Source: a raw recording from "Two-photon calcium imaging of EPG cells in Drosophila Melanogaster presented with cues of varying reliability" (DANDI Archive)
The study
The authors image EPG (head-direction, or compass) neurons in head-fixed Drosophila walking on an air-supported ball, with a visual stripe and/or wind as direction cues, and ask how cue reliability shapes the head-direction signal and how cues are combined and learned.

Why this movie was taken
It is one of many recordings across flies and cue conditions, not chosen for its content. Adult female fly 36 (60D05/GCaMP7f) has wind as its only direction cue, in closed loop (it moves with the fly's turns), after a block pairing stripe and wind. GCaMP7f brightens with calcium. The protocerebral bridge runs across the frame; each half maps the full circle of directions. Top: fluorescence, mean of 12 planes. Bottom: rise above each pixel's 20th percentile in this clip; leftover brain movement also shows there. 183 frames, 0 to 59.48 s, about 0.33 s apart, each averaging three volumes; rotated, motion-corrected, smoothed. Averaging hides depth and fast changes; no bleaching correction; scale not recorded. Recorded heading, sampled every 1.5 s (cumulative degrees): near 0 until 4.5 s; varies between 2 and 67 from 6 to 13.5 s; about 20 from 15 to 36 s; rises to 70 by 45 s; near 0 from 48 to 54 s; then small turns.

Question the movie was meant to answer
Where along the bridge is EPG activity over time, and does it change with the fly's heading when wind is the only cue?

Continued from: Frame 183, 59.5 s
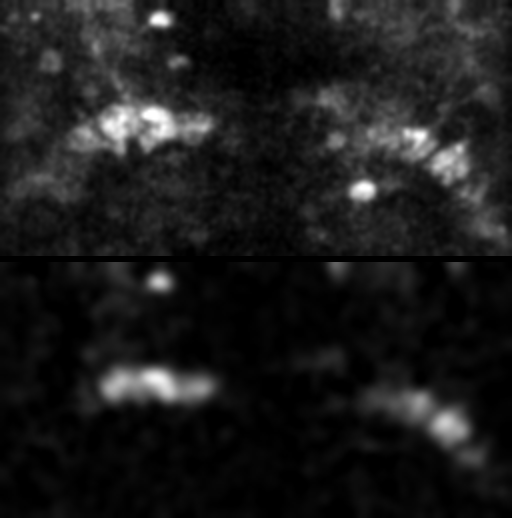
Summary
EPG neurons form a compass: one activity bump on the ellipsoid body ring is sent to both halves of the bridge. In other work, recurrent excitation and inhibition hold the bump, PEN neurons rotate it during turns (PMC5440168), and ring neurons anchor it to cues, ER1_b neurons to wind (PMC9477501). Here the two bridge bumps moved together, so one bump probably rotated. It was weak until 5.2 s and strengthened by 6.2 s as turning began. It then swung forward to 7.5 s, back to 8.8 s, forward to about 13 s and back by 16 s while dimming, much as heading went 46, 2, 67 and 20 degrees. While sampled heading stayed near 20 degrees, the bump drifted, fell near baseline around 20.9 s and 26 to 28 s, and re-formed farther forward. After a third silence it reappeared faintly near that place at 37.3 s, then swept back as it strengthened by 37.9 s. It advanced during the climb toward 70 degrees and retreated nearly two glomeruli by 46.7 s. It nearly vanished again at 53.6 s, re-formed, moved back to its old place by 54.9 s, advanced until 57.8 s, then turned partly back.

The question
Yes while the bump is strong, and poorly while it is weak. The movie shows where EPG activity lies: outer groups of one half and inner groups of the other at 11.8 s, and the reverse at 46.7 s. In the strong periods position follows recorded heading (correlation about 0.8, one glomerulus per 40 degrees, close to the 45 expected), and stays within about 30 degrees of that relation at the heading samples. In the quiet periods it does not: the weak bump lies about one glomerulus behind the relation at the start and more than one and a half ahead at 31 s. Those two positions are about three glomeruli apart, while heading differs by only 20 degrees. Because wind moves with the fly, its contribution cannot be separated from self-motion, and heading every 1.5 s may hide turns.

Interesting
1. The bump wanders while weak and rejoins the strong-state relation when drive returns, most clearly at 37.3 to 37.9 s, when it sweeps back more than a glomerulus though recorded heading hardly changes. A weak memory may drift in pauses and wind may correct it once the fly moves; an unsampled turn could look the same. The displacement is fairly certain, the cause is not. Drift is not inevitable: in another fly with wind only, and in this fly with stripe and wind, a dim bump kept nearly the same place through more than ten seconds of steady heading. Continuous heading with wind on, off or rotated during pauses would test this; EPG voltage recordings would show whether a subthreshold bump persists.

2. Bump strength rises near turning and falls when heading is steady, here and in two other recordings of the dataset, suggesting that self-motion sets gain. I am moderately sure, because strength also stays high near 44 s with steady heading and begins to fall after 13.4 s during a turn. Regressing amplitude on walking and turning speed, with and without wind, would separate movement from cue effects.

3. At 31.0 s small signals appear at the far outer end of one half and below the inner glomeruli of the other. They sit off the places where glomeruli light in another recording of this fly, and one outlasts the bump, so slow tissue movement or other cells are more likely than extra EPG activity. Confidence is low. Separate planes and a calcium-independent red marker would decide.

